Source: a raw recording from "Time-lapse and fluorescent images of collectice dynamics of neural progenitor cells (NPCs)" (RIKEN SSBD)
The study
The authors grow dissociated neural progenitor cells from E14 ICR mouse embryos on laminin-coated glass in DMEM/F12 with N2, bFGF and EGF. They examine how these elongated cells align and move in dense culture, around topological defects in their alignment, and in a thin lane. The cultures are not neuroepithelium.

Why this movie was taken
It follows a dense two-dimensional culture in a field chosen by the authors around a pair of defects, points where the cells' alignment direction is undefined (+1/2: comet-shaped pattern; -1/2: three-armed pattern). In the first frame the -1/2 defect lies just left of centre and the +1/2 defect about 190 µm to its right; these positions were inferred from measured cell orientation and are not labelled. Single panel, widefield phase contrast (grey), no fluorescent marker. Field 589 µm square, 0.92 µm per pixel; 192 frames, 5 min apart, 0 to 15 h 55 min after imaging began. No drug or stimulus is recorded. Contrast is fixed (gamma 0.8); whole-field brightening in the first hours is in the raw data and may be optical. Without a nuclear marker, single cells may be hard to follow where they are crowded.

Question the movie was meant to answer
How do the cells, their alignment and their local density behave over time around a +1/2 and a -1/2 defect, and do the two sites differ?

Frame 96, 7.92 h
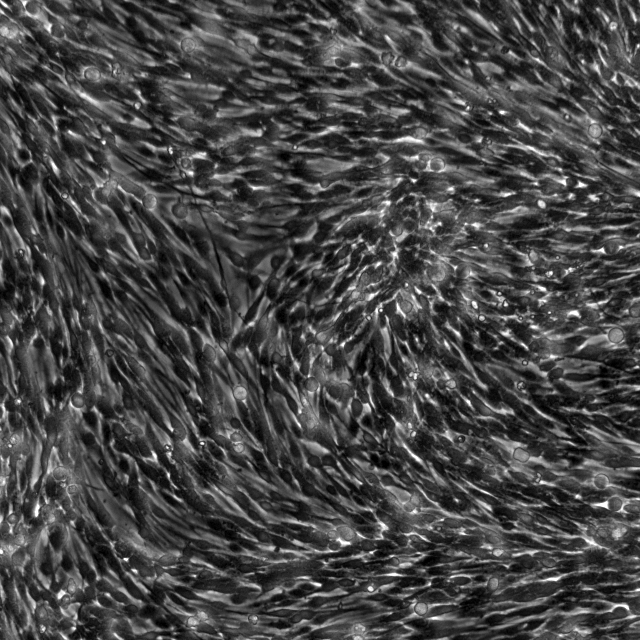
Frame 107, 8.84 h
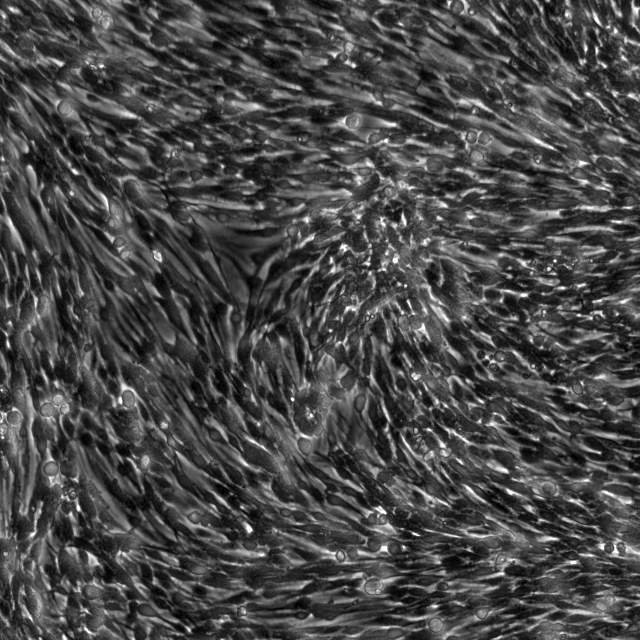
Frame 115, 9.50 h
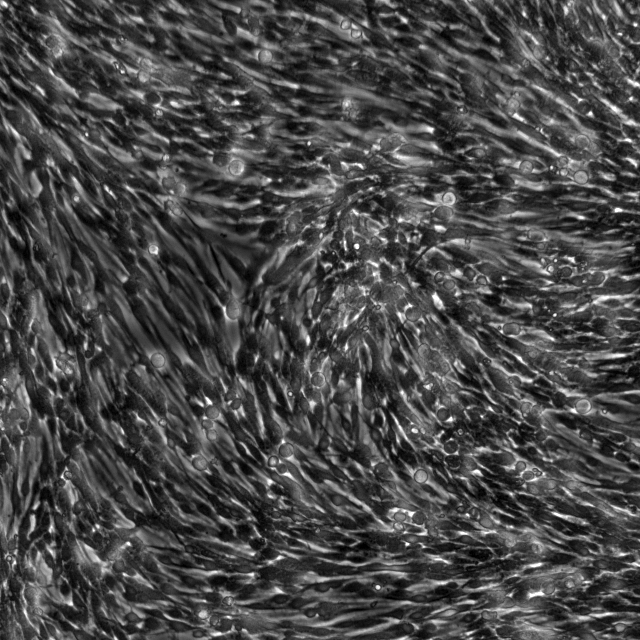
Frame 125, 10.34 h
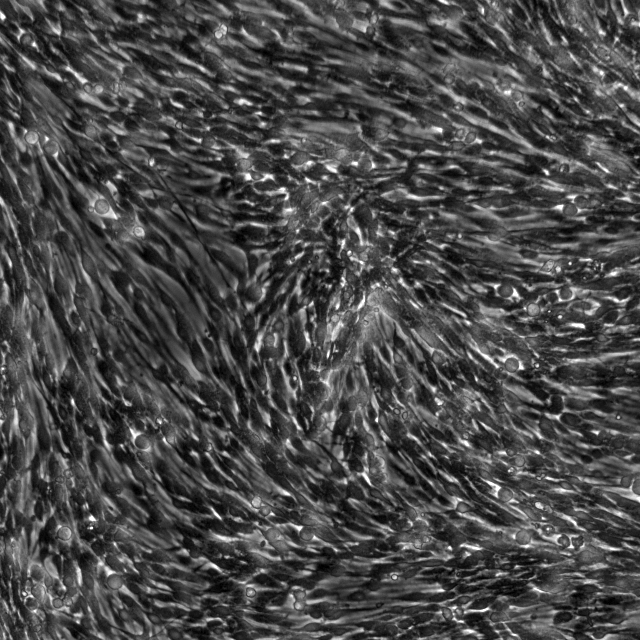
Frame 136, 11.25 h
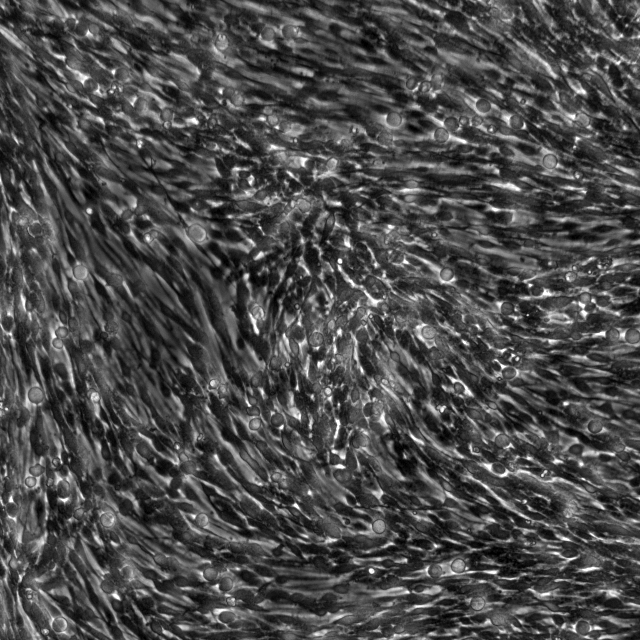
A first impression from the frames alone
The +1/2 defect stays put for hours, then runs head-first into a stationary -1/2 defect faster than its cells drift, and the pair cancels. Notes: separation stayed roughly 150-160 µm until about 8.3 h, fell to about 65-75 µm by 10.3 h, and no central pair remained by about 11.5 h. Cells drifted the same way at roughly 10-16 µm/h, slower than the defect. Established knowledge: head-first motion of +1/2 defects fits extensile nematics, and opposite defects attract elastically. The long stall followed by sudden motion is not explained by constant self-propulsion. Inference: pinning by substrate, crowding or core structure may have been released, or attraction took over when cells could turn more easily.

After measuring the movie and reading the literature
Alignment flaw stalls, drifts sideways, then cancels
In one pair of alignment flaws in a dense sheet of mouse neural progenitor cells, the comet-shaped flaw lingered for about four hours, then moved roughly 0.1 mm, first obliquely and then sideways rather than head-first, and cancelled with a nearly stationary three-armed flaw while the nearby cells streamed the same way more slowly.

This is one event, and its cause cannot be tested with the material available: that needs many pairs and perturbations. The lane movie has no outlines of cells.

Neural progenitors line up like a liquid crystal. The first reader reported that a comet-shaped flaw (+1/2) waited for hours, ran head-first into a stationary three-armed flaw (-1/2) faster than its cells, and cancelled.

Much of this is there. Four smoothings place the pair about 200 µm apart at first, 133 µm at 4 h, about 140-160 µm from roughly 5 to 8 h, and gone by 11.0-11.4 h, with the -1/2 almost still. The defect outran its cells, 33 against 16-19 µm/h in x by two flow methods. But the stall covers about four hours only, after an earlier noisy approach and partial retreat.

'Head-first' does not hold. Across the run the motion was mainly sideways in 27 of 34 frames, about 31 µm/h against 8 head-ward, in every setting tried and after correcting for the nearby -1/2. The start was oblique: only 5 of the first 12 frames were mainly sideways, and the slow motion just before was head-ward.

Local cell flow is the best available account of when the defect moved. It explains the change from stall to run better than 1/separation (R2 0.80 against 0.27), and director change in the run is fitted best by flow at the true time, against 10 of 10 time shifts. Several results go the other way. Inside the run, flow and speed hardly correlate (r 0.33), so the agreement rests on one switch. Flow covers about 58% of the distance, most director change is unexplained, a second flow method shows weaker stall contrast, and flow was not shown to lead. Attraction may add the remainder, but the residual approach weakened as the pair closed. Pinning is not excluded.

The comet's tail seam moved more slowly than the winding point, 5-15 µm/h lower down, but was not fixed as I first wrote.

Could processing have made this? Spatial smoothing of 20-40 px and temporal smoothing blur an extended, crowded core, and finer smoothing shows extra defects; position within the core is therefore uncertain by tens of micrometres. Phase contrast projects overlapping cells, so apparent cancellation is possible. The authors' choice of a field with a pair selects for such events. Drift and repeated frames were excluded.

The nearest paper opened is PMC10019763: mobile defects cancel, separate ones stay still, in contractile myoblasts. What is left as new is one defect that did both and moved mainly sideways. The source paper could not be read. A new case of a known kind.

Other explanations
1. Head-first extensile self-propulsion as the main driver (about 10%). For: head-ward motion of 16-18 µm/h in frames 85-109. Against: 27 of 34 run frames mainly transverse.
2. Elastic attraction (about 20% as main cause; may supply the residual). For: opposite charges cancel; residual approach after flow subtraction is positive in the run. Against: residual was about zero or negative in frames 49-97 at 147-155 µm, and in the run fell from 14 to 9 µm/h as separation fell from 136 to 60 µm, the reverse of 1/separation; r of residual with 1/separation in the run is -0.43. The -1/2 barely moved.
3. Pinning then release (about 15%). For: stall, crowded core, slow tail seam. Against: no release event or substrate mark identified. Not excluded.
4. Chiral active force (about 5%). For: transverse motion. Against: no steady sideways motion in the stall. Untested.
5. Apparent cancellation only, from overlapping layers or lost order in the crowded core (about 10%). For: low local order, overlapping cells, extra fine-scale defects. Against: four smoothings agree and no central pair returns in the sampled later frames at 30-40 px.

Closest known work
Nearest opened: PMC10019763 (passages read), C2C12 myoblasts. Same: mobile +1/2 defects cancel with -1/2 defects at about 20 µm/h; others are stationary (<10 µm/h), with cells converging from the head. Differs: contractile, tail-first; mobile and stationary defects are separate groups. Left as new: one defect that stalls and then travels mainly sideways, in neural progenitors.
PMC11127047 (passages): theory of steering defects, includes pair cancellation and elastic forces.
PMC9929493 (passage): theory, an activity boundary slows and traps defects; none was shown here.
PMC11923915 (passages): neural progenitors as extensile nematics in ratchets; no cancellation in passages seen.
PMC8791053 (keywords matched references only; abstract): theory of flow around isolated defects.
PMC12247727 (abstract only): glioma defects.

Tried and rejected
- Indexing error in the first kymograph: discarded, redone.
- Stage drift, duplicate frames: excluded.
- Comet axis biased by the nearby -1/2: corrected, no change.
- 1/separation law: poor fit, raw or flow-subtracted.
- Time-shifted flow as a null for the director fit: 10 of 10 shifts lower than the true timing.
- 'Immobile tail seam': withdrawn.
- Flow leading the defect: inconclusive.
- Lane movie as replicate: unsuitable.

